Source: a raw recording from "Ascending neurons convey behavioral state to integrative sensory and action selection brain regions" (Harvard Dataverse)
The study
The authors screen ascending neurons, which project from the ventral nerve cord to the brain of adult Drosophila. They image the axons in the neck connective while a tethered fly behaves on a ball, spontaneously or after CO2 puffs.

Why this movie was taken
It is the representative recording for one of 50 driver lines, each labelling different neurons; lines are not controls for each other. Here R39G01-Gal4 drives OpGCaMP6f (cyan, calcium) and tdTomato (red, activity-independent) in an adult female; whitish means both are bright. Top: side camera, fly facing right, scale unknown. Bottom: synchronized two-photon cross-section of the connective, about 0.16 µm/pixel horizontally. White outlines and magenta numbers (0-2) are burned-in axon ROI marks. 300 frames at 30 frames/s, 0-9.97 s; the two-photon image updates only about 4.3 times/s. No CO2 puff is recorded. This is seconds 127-137 of a compressed 150 s composite, chosen automatically from fluorescence traces, then cropped and shrunk. Speckle is noise and can hide small changes; black or warped margins are probably padding or motion correction.

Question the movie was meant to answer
Does fluorescence in the marked axons vary over time, and does it bear any relation to what the fly is doing?

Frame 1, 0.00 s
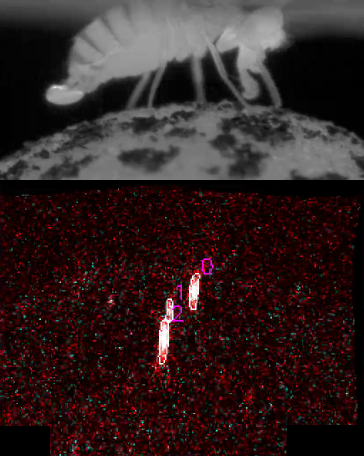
Ascending neurons carry reports of what the body is doing up to the brain. Their dendrites lie in the ventral nerve cord, where leg and abdominal circuits operate, and their axons climb through the neck connective, cut here in cross-section. R39G01-Gal4 labels a small set of them, with three axon regions marked. When such a neuron fires, calcium enters the axon and OpGCaMP6f brightens, while tdTomato should hold steady and so reveals movement or focus shifts. The experiment asks whether calcium in these axons rises and falls with the fly's actions.

The fly is standing, with several legs planted on the ball, and one frame cannot show whether she is about to walk. Her abdomen curls down and ends in a smooth, bright ellipsoid, probably an egg held at the ovipositor, though an everted terminal structure or a droplet is possible. A thick appendage hanging below the head is probably the extended proboscis.

Regions 0 and 2 have whitish cores, so calcium indicator and tdTomato are both strong there, whereas the thin region 1 looks dimmer and is harder to judge inside its white outline. Calcium may already be raised in 0 and 2, but without a baseline this could equally be high resting indicator fluorescence.

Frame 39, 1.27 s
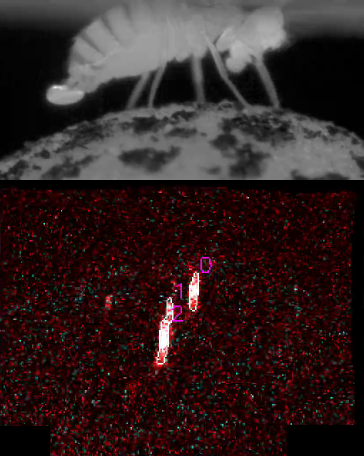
The fly has folded her proboscis back under her head, confirming that the hanging appendage was the proboscis. It stays fully extended until about 0.55 s, is half folded by 0.7 s, and by about 0.9 s is a compact lump below the head, where it stays. The motor neurons that swing the proboscis lie in the brain's subesophageal zone (PMC5315463), so its withdrawal needs no leg movement: the feet remain planted and the ball's pattern does not turn. No food or puff is evident, so this extension was probably spontaneous.

The marked axons show no clear response. The indicator signal in regions 0 and 2 varies by only a few percent between scans through the retraction, and tdTomato stays steady. These neurons therefore do not obviously signal this one retraction, although near-saturated display and OpGCaMP6f's lag could hide a modest change. The abdomen and the egg-like body at its tip are unmoved.

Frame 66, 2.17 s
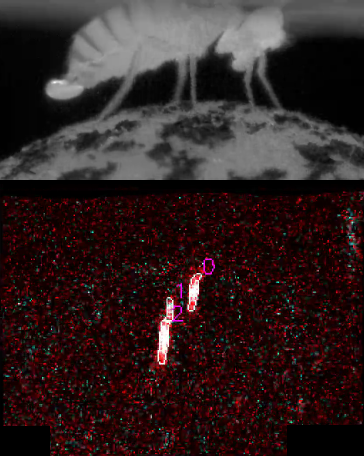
The fly has switched from standing to walking, after a second proboscis extension that began while her feet were still planted. The proboscis unfolds from about 1.55 s and hangs fully extended by 1.73 s. A foreleg then swings forward, and at 1.93 s the ball's pattern jerks toward her tail, as it would if the legs pushed her forward. With both forelegs off the ball at 2.00 s the pattern swings back toward her head, almost undoing that first push, before a sustained tailward run begins at about 2.1 s. Walking therefore starts with a false start. By 2.17 s the proboscis is nearly withdrawn, and the legs have taken new footholds. This repeat suggests bouts of proboscis extension, and here leg circuits of the ventral nerve cord, probably under descending drive, join late in the bout.

The marked axons still give no distinct calcium rise: regions 0 and 2 remain at their starting level, with tdTomato strong. Region 0's slight change of shape, and faint spots appearing elsewhere, fit the connective shifting as she moves. Sustained walking is only about 0.1 s old, so a walking response could still follow.

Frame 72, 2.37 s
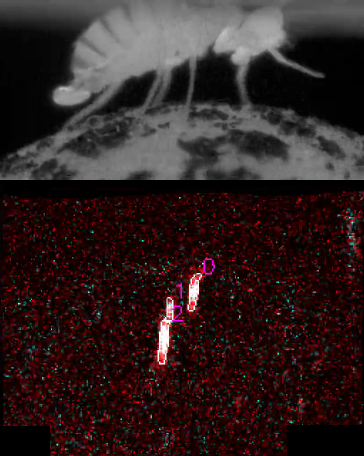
The fly strides forward briefly, then the ball's motion reverses. In the first 0.13 s the forelegs swing forward and take new footholds in quick succession, and the ball's pattern runs toward her tail, as expected from legs pushing her ahead. The pattern stalls at about 2.33 s, with both forefeet planted, then by 2.37 s moves back toward her head and also up the ball's near face as a foreleg lifts again. She has probably braked and begun a backward or sideways adjustment, although the ball could also be recoiling briefly against the planted legs. Stepping this fast is patterned by leg circuits in the ventral nerve cord, so any ascending neuron reporting it would need to track a rapid change of state.

Her proboscis stays withdrawn, and the abdominal tip with its probable egg curls slightly downward.

The connective image appears to be the same held scan throughout, so it cannot yet show whether the axons respond to these steps.

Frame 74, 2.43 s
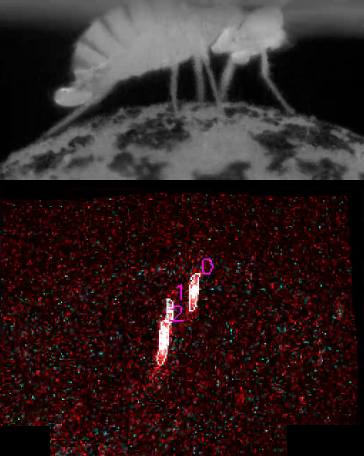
The fly is now walking backward, and the recoil suggested in the previous note looks unlikely: the ball's pattern keeps running toward her head, fast and in the same direction across the whole interval, still climbing the near face a little, so a sideways component is probable. Her feet fit a reversed step cycle. Both forefeet move tailward against the ball, the raised one coming down behind where it had been held; a hind leg reaches further back, while middle feet travel headward with the surface, as legs in stance would. In other work, descending "moonwalker" neurons trigger such reversals by redirecting leg circuits in the nerve cord; whether they act here is unknown.

A new scan of the connective arrives at 2.40 s. Regions 0 and 2 stay whitish without clear brightening, and tdTomato spreads slightly below region 2, probably from movement. The reversal is under 0.1 s old, too soon for the indicator to rule out a response.

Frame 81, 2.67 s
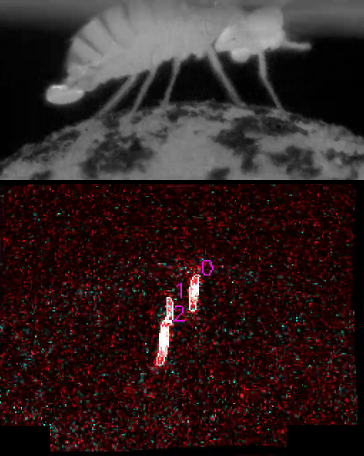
The fly ends her backward excursion and walks forward again. The ball's pattern runs toward her head until about 2.47 s, nearly stalls through 2.53 s, then by 2.60 s runs toward her tail and keeps going. The hind leg stretched behind her comes forward as the reversal ends, and the forelegs reach ahead. Planted feet then travel tailward with the surface while one foreleg swings out in front of her head by 2.67 s, as in forward stance and swing. The backward bout therefore lasted only about 0.15 s, probably a short correction within walking rather than sustained retreat. Leg circuits may have switched direction under changing descending drive, with leg feedback helping time each step.

A fresh connective scan at 2.63 s, about 0.3 s after the reversal began, shows no distinct calcium rise: regions 0 and 2 keep whitish cores, and region 1 remains unclear. This weakens the case for a large response to backward stepping, though near-saturation could mask a modest one. The renewed forward walk is too recent to judge.

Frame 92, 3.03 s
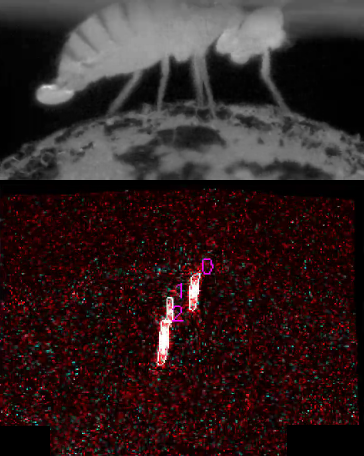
The fly reverses again, so the first backward bout no longer looks like an isolated correction: her leg circuits now seem to alternate between forward and backward walking. She walks forward until about 2.87 s while the ball's pattern runs quickly toward her tail, slows and then nearly stalls through 2.90 s. By 2.97 s the pattern runs toward her head, with less sideways drift than before. One middle foot and one hind foot travel headward with the surface, as in backward stance, while the opposite-phase middle leg steps tailward against it. Changing descending commands probably drive the switch, though a response to leg or load feedback is possible.

Her abdomen extends slightly tailward, starting before the reversal, perhaps a posture shift. The proboscis stays withdrawn.

Regions 0 and 2 show no distinct calcium rise during forward walking, and tdTomato stays strong. Their latest scan arrives by 2.87 s, before the reversal, so it cannot test a response to it.

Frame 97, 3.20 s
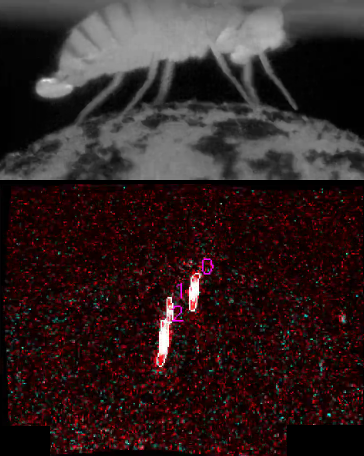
The fly keeps walking backward, and after about a quarter of a second this bout has already outlasted the first. The ball's pattern creeps toward her head at first, then speeds up after 3.13 s, climbing its near face slightly, so some sideways drift may have returned. Her legs make complete reversed steps: one hind foot lifts and lands well behind by 3.17 s, then travels headward with the surface. One middle foot also rides headward in stance while the other steps tailward. A foreleg lifts and reaches ahead while the other moves back beneath the head. The slow-then-fast progress probably reflects leg circuits settling into a backward rhythm. Her abdomen stays stretched tailward, and late in the bout its tip rises slightly, perhaps as her posture changes.

A new connective scan at 3.10 s, early in this bout, shows the whitish cores of regions 0 and 2 slightly larger than in any earlier scan, while tdTomato is unchanged. The indicator signal is only about 5% above its starting level, within the earlier scatter, so this may be the first hint of a calcium rise in these axons or simply noise. No later scan yet samples the fast phase.

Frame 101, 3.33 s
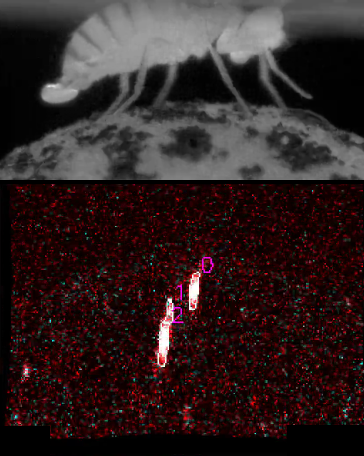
Calcium rises in the axons of regions 0 and 2 while the fly sustains her fast backward walk, now about 0.4 s old. A new connective scan at 3.33 s shows more indicator signal in both regions, about 10% above the level of the first 2.7 s as displayed, with larger whitish cores. tdTomato in the same axons changes by only about 2%, so movement or a focus shift does not easily explain the gain. Because part of each core is at the display limit, the true rise is probably larger. The brightening could reflect backward walking, walking in general, or the tailward-stretched abdomen that began before this bout; one scan cannot separate them. Region 1 shows no change above its noise.

The ball's pattern runs quickly toward her head and climbs its near face, so the sideways component persists, and its advance slows slightly in the last step before 3.33 s. Her middle legs alternate in opposite phase: one foot rides headward with the surface while the other steps tailward, so they cross beneath the thorax. A foreleg lifts off and ends stretched ahead of the head. Coordinated steps like these suggest that local leg circuits are sustaining reverse walking, probably under continuing descending drive. The abdominal tip sinks and draws slightly headward, undoing part of its recent stretch.

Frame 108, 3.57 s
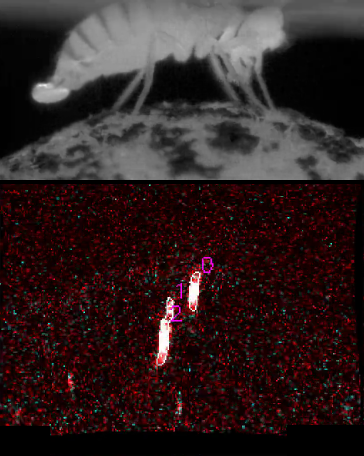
The fly brings her backward walk to a halt after about half a second and starts a third proboscis extension as she stops. The ball's pattern runs quickly toward her head through 3.40 s, reaches its furthest point near 3.47 s, then creeps back toward her tail. The raised foreleg comes down and the middle legs swing far forward, so by 3.5 s middle and fore feet cluster beneath the head while the two hind legs brace behind. From about 3.45 s the proboscis unfolds among these legs and hangs partly extended by 3.57 s, so brain feeding circuits become active just as the leg circuits leave the stepping rhythm. The slow tailward creep resembles braking followed by a tentative forward push, though settling of the ball against planted legs is possible. Her abdomen stretches further tailward and lifts as the backward walk ends.

A new scan at 3.57 s, about 0.1 s after the halt, shows that calcium in regions 0 and 2 remains raised, about 10 to 15% above its starting level as displayed, against a tdTomato change of at most about 5%. Two successive scans in two axon regions make chance flicker unlikely. The rise fits the backward bout just ended or the stretched abdomen, whereas the proboscis has only just moved.

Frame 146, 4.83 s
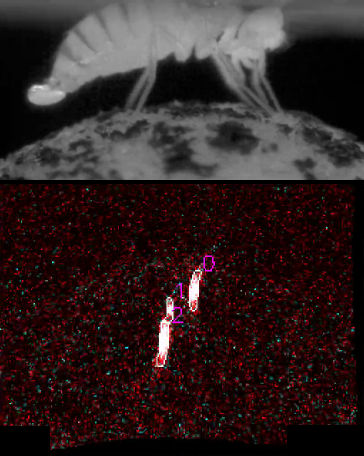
The fly has stopped walking and stands for about a second, yet calcium in regions 0 and 2 stays raised. Five new scans put the displayed indicator signal about 11 to 18% above its starting level in region 0 and 7 to 12% in region 2, with tdTomato within about 5% of its own start. Calcium left over from walking should have begun to fade, so these axons are probably still active and are not simply reporting steps. Region 1 only flickers.

Her standing posture differs from the one at the start. Her middle and fore feet are clustered beneath the head, and her abdomen dips as she settles, then slowly stretches further tailward and lifts slightly. Sustained abdominal stretch or this leg posture therefore becomes a better candidate than walking for what the axons report, although a slow after-effect of walking remains possible. By 3.77 s one hind foot has stepped forward to join its partner. The ball's pattern springs back slightly by 3.85 s and then barely moves, so leg circuits have probably moved from rhythmic stepping to steady muscle tone.

The third proboscis extension peaks at about 3.7 s and is folded by 4.0 s, and a fourth begins to unfold at about 4.75 s. The raised signal outlasts the folding, so proboscis movement does not explain it.

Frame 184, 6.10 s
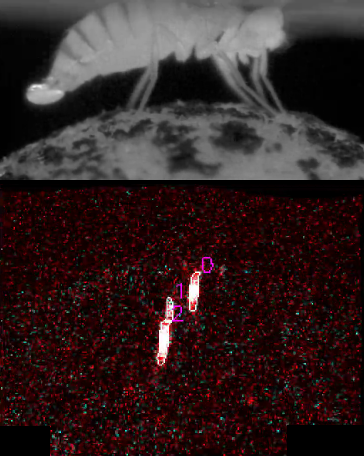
The fly keeps standing and completes a fourth proboscis extension: her leg circuits hold steady support while the feeding motor system runs on its own. The proboscis unfolds between the forelegs, is fully lowered from about 5.0 to 5.35 s, and is folded again by 5.6 s. The feet stay planted and the ball barely moves, so the change beneath the head is the proboscis withdrawing rather than a step. Her abdomen remains stretched tailward and reaches its furthest extension in these frames.

Regions 0 and 2 stay at their raised calcium level for more than two seconds after walking stopped, roughly 15% and 10% above the start as displayed, with tdTomato steady. Neither the unfolding nor the folding of the proboscis produces a matching step in the signal, and the first two extensions occurred at the lower level. These axons therefore appear not to follow the proboscis cycle. A long-lasting state, such as the stretched abdomen or the gathered front legs, fits better, though saturation could hide small changes. Region 1 still only flickers. Faint spots reappear near region 0 by 5.67 s, probably because the connective shifts slightly.

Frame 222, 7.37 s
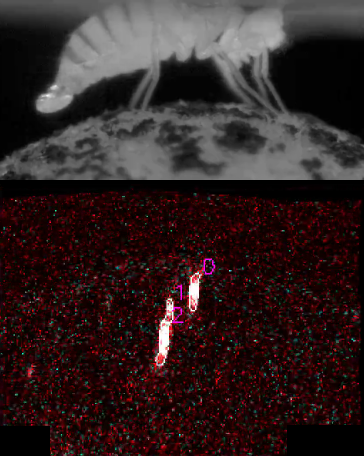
The fly extends her proboscis a fifth time while standing, then begins to draw and curl her abdomen downward. The proboscis is still folded at 6.30 s, is fully lowered from about 6.5 to 6.75 s, and is nearly folded by 7.0 s. Her feet stay planted and the ball barely moves. The last three extensions follow one another at intervals of about 1.3 to 1.6 s, so a slow feeding or exploratory rhythm in the brain seems to be running. In other work, females exploring before egg laying extend the proboscis and bend the abdomen to the substrate, although proboscis extension is not exclusive to egg laying (PMC10713638). The abdominal movement is slower: the tip draws headward and down from about 6.6 s, pauses from 7.1 s, and starts down again in the last frame. Ventral abdominal muscles, driven from the nerve cord, are probably shortening. With a probable egg at the tip, this could be an egg-laying movement, but the tip does not touch the ball.

Calcium in regions 0 and 2 stays raised through both actions, with tdTomato steady and no separate response to the extension. Region 1 only flickers. Image margins shift and faint spots appear during the extension, so proboscis movement probably displaces the connective too.

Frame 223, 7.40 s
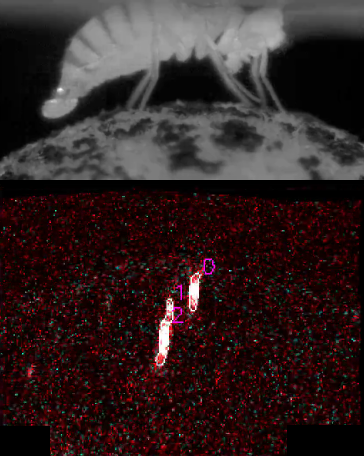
The fly's abdominal curl abruptly speeds up. In a single frame, about 0.03 s, the tip swings clearly further down and headward, carrying the egg-like body closer to the ball but still not touching it. The slow bend of the previous note has therefore become a quick flexion, probably a stronger burst from the nerve cord's abdominal motor neurons to the ventral muscles. Such bending would suit an attempt to place or expel an egg, but nothing is released, so a postural or cleaning movement remains possible.

Her legs join in: one or both middle legs shift tailward beneath the thorax, clearly further than the ball's pattern, which moves only slightly tailward. A foot has probably lifted or slid while the others push a little. This could be bracing for the abdominal movement or the start of a step.

The connective image is the same held scan, so the axons' response to this flexion is not yet sampled.

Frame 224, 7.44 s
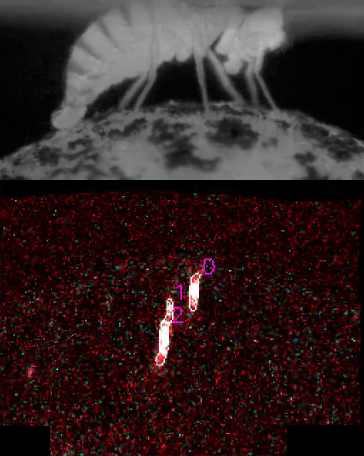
The fly's abdominal flexion carries the egg-like body down to the ball: its lower edge now meets or overlaps the ball's outline, where a gap remained a frame earlier. The abdomen bends more steeply downward as a whole, so the ventral muscles probably keep shortening along several segments. Pressing the ovipositor to a surface would fit the ovipositor contact that females make while exploring or laying (PMC10713638), but the body is still attached, and a side view cannot prove contact.

Her legs join in more fully. One middle foot swings well tailward, clearly outpacing the surface, while the fore and hind feet shift slightly tailward together with the ball's pattern, which also climbs a little on the side nearest her head. This looks like a small forward, perhaps partly sideways push with a middle leg repositioned, perhaps bracing for the abdominal movement, though walking may be starting.

The connective scan is still the held one, so axonal calcium during this flexion remains unsampled.

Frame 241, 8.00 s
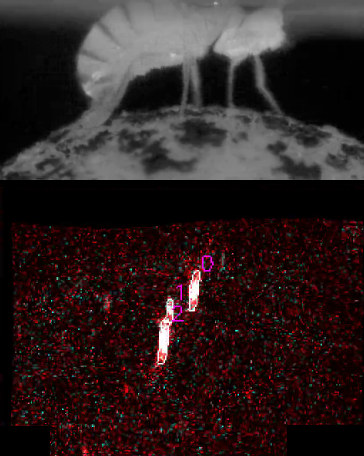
The fly brings her hind legs to her abdominal tip, so the curl now looks like part of an egg-laying or cleaning sequence, perhaps helping to free the egg-like body. Between about 7.6 and 7.75 s the ball's pattern drifts slightly toward her head while the tip is pulled further headward under the body, as if she leaned back onto it. Both hind legs then slant tailward, and by 7.90 s they lie parallel beside the body. Within the next 0.1 s they overlap the tip, the abdomen bends further under, and the ball's pattern jumps tailward with the middle feet, so the remaining legs have probably pushed against it. In other work, terminalia grooming can follow egg expulsion, after the female curls her abdomen and walks forward (PMC10713638). The egg-like body is no longer distinct here, but the legs may simply hide it; release cannot be claimed.

New scans now sample the flexion. Calcium in regions 0 and 2 stays raised, with no further step as the tip goes down and no immediate fall when the stretched abdomen bends under. If the axons report abdominal posture, they do so with a delay or for more than simple stretch. A large margin shift at 8.00 s suggests the connective was strongly displaced, yet tdTomato in the marked axons is steady. This latest scan is too early to test the hind-leg action.

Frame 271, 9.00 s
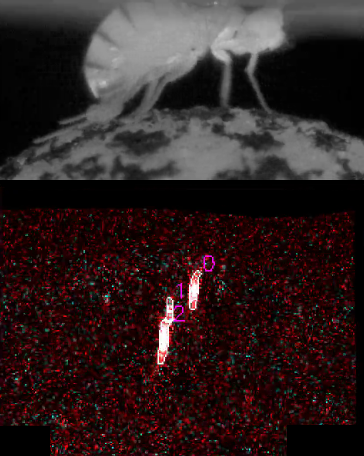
The fly keeps her hind legs at the abdominal tip and works them repeatedly, which strengthens the case for terminalia cleaning or egg removal over simple postural bending. One hind foot flicks out behind the tip at 8.03 s and again by 8.67 s, a hind leg lies along the ball by 8.84 s, and by 9.00 s two leg ends stretch tailward. Her other legs first make a short forward push: one foreleg reaches ahead from 8.17 to 8.34 s, the ball's pattern moves tailward, swings back toward her head, then runs tailward again, and both forefeet are planted by about 8.50 s. The middle feet end far tailward, probably leaving the forelegs to brace her. Nerve-cord circuits thus seem to support with some legs while the hind pair sweeps. The rounded form among the hind legs could be the egg-like body, but its release remains unproven.

Calcium in regions 0 and 2 now falls. The raised level holds at 8.23 s, but by 8.47 s both regions are only about 4% above their starting level as displayed, and they stay within about 7% to the end of the interval, while tdTomato does not drop. The fall comes about a second after the abdomen flexed and about half a second after the hind legs reached the tip, so it could mark the end of a stretched-abdomen posture or the switch to grooming. The connective remains displaced, so a small contribution from movement cannot be excluded. Region 1 only flickers.

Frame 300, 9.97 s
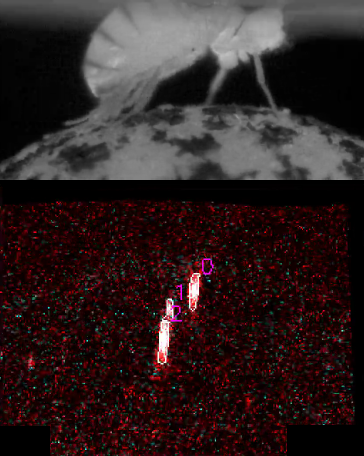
The fly keeps her hind legs working at the abdominal tip while the ball rocks beneath her and she creeps forward. The ball's pattern swings tailward and headward about four to five times a second, with a small net tailward drift of roughly a quarter of her body length. Repeated hind-leg strokes against the ball probably drive the rocking, with the forelegs pulling her ahead, rather than a walking rhythm. One foreleg swings out ahead of her head by 9.17 s and is planted further forward by 9.34 s. A hind foot flicks out behind the tip again by 9.27 s and is repeatedly stretched tailward from then on, which fits rhythmic cleaning or egg removal. The egg-like body cannot be separated from the legs. From about 9.5 s her proboscis lowers partway below the head and stays there, clear of both forelegs, without a full extension.

Calcium in region 2 is back near its starting level, and region 0 reaches its own by 9.83 s, while tdTomato is steady or slightly brighter, so the decline is not simply lost focus. Region 1 only flickers. Across these ten seconds, the signal in regions 0 and 2 therefore rises during backward walking, stays high through standing with a stretched abdomen, and falls during hind-leg work at the tip. It does not follow individual steps or proboscis extensions.

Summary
Ascending neurons carry signals about body actions from the ventral nerve cord to the brain. OpGCaMP6f reports calcium in their axons, while tdTomato helps expose movement.

The fly stands with her proboscis extended until about 0.55 s, and it is folded by about 0.9 s. A second extension (about 1.55–2.2 s) merges into walking, which starts with a brief false start at 1.93–2.03 s. Leg circuits then alternate quickly between forward and backward stepping: backward at about 2.37–2.5 s, forward until about 2.87 s, then backward until about 3.47 s. She then stands for nearly four seconds with her abdomen stretched tailward and her middle and fore feet gathered beneath the head, extending her proboscis three more times (about 3.45–4.0, 4.75–5.6 and 6.33–7.0 s). Her abdomen draws in from about 6.6 s, with an abrupt flexion at 7.40 s that brings the probable egg near or onto the ball. From about 7.9 s her hind legs work at the abdominal tip while the ball rocks and she creeps forward.

Calcium in regions 0 and 2 changes slowly over this sequence. It begins to rise at about 3.1–3.3 s, stays raised until about 8.2 s, and returns to or near its starting level by the end.

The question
The movie answers partly: fluorescence does vary, and slowly, in two of the three marked regions. The displayed indicator signal is about 10–15% higher in region 0 and about 9% higher in region 2 from 3.33 to 8.23 s than in the first 2.7 s, while tdTomato stays level, so movement or focus does not easily explain it. Part of each core is at the display limit, so the true change is probably larger. The two regions rise and fall together. Region 1 shows no change above its noise.

The rise starts during the second backward bout but outlasts it by more than four seconds, so these axons do not simply report stepping. It does not follow proboscis extension: five extensions occur, the first two at the low level. The best match is the tailward stretch of the abdomen, which develops from about 2.7 s as the signal climbs (correlation about 0.8–0.9 up to 7.4 s). However, the signal falls only about a second after the abdomen flexes, around 8.2–8.5 s, when the hind legs are already at work. With a single rise and fall, abdominal posture, the gathered leg posture, a slow after-effect of walking and a longer-lasting internal state cannot be separated.

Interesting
First, calcium stays high through nearly five seconds that include standing still (3.33–8.23 s). This could be a signal of abdominal posture or of an egg-laying state; I am fairly confident of the rise, much less of its meaning. Comparing raw, tdTomato-normalised fluorescence with abdominal extension across the whole trial, and imaging while the abdomen is passively bent, would test it.

Second, the abdomen bends an egg-like body toward the ball, then the hind legs work at the tip (7.4–9.97 s). In other work, egg laying includes ovipositor contact, abdomen curling with forward walking after expulsion, and optional grooming of the terminalia (PMC10713638). The sequence here resembles that, but the body's identity and release are uncertain. A rear camera, and comparing virgin with egg-carrying females, would test it.

Third, proboscis extension recurs without visible food, the last three at intervals of about 1.3–1.6 s while she stands. It could be a feeding-related or an exploratory rhythm, since females also extend the proboscis when exploring for egg-laying sites (PMC10713638). Longer recordings across hunger and mating states could separate these.

Fourth, forward and backward walking alternate within about 1.5 s. This could reflect competing descending commands or a response to leg or load feedback. I am fairly confident of the reversals, not their cause. Silencing moonwalker neurons (PMC7710706) or leg proprioceptors while tracking ball rotation would separate these.

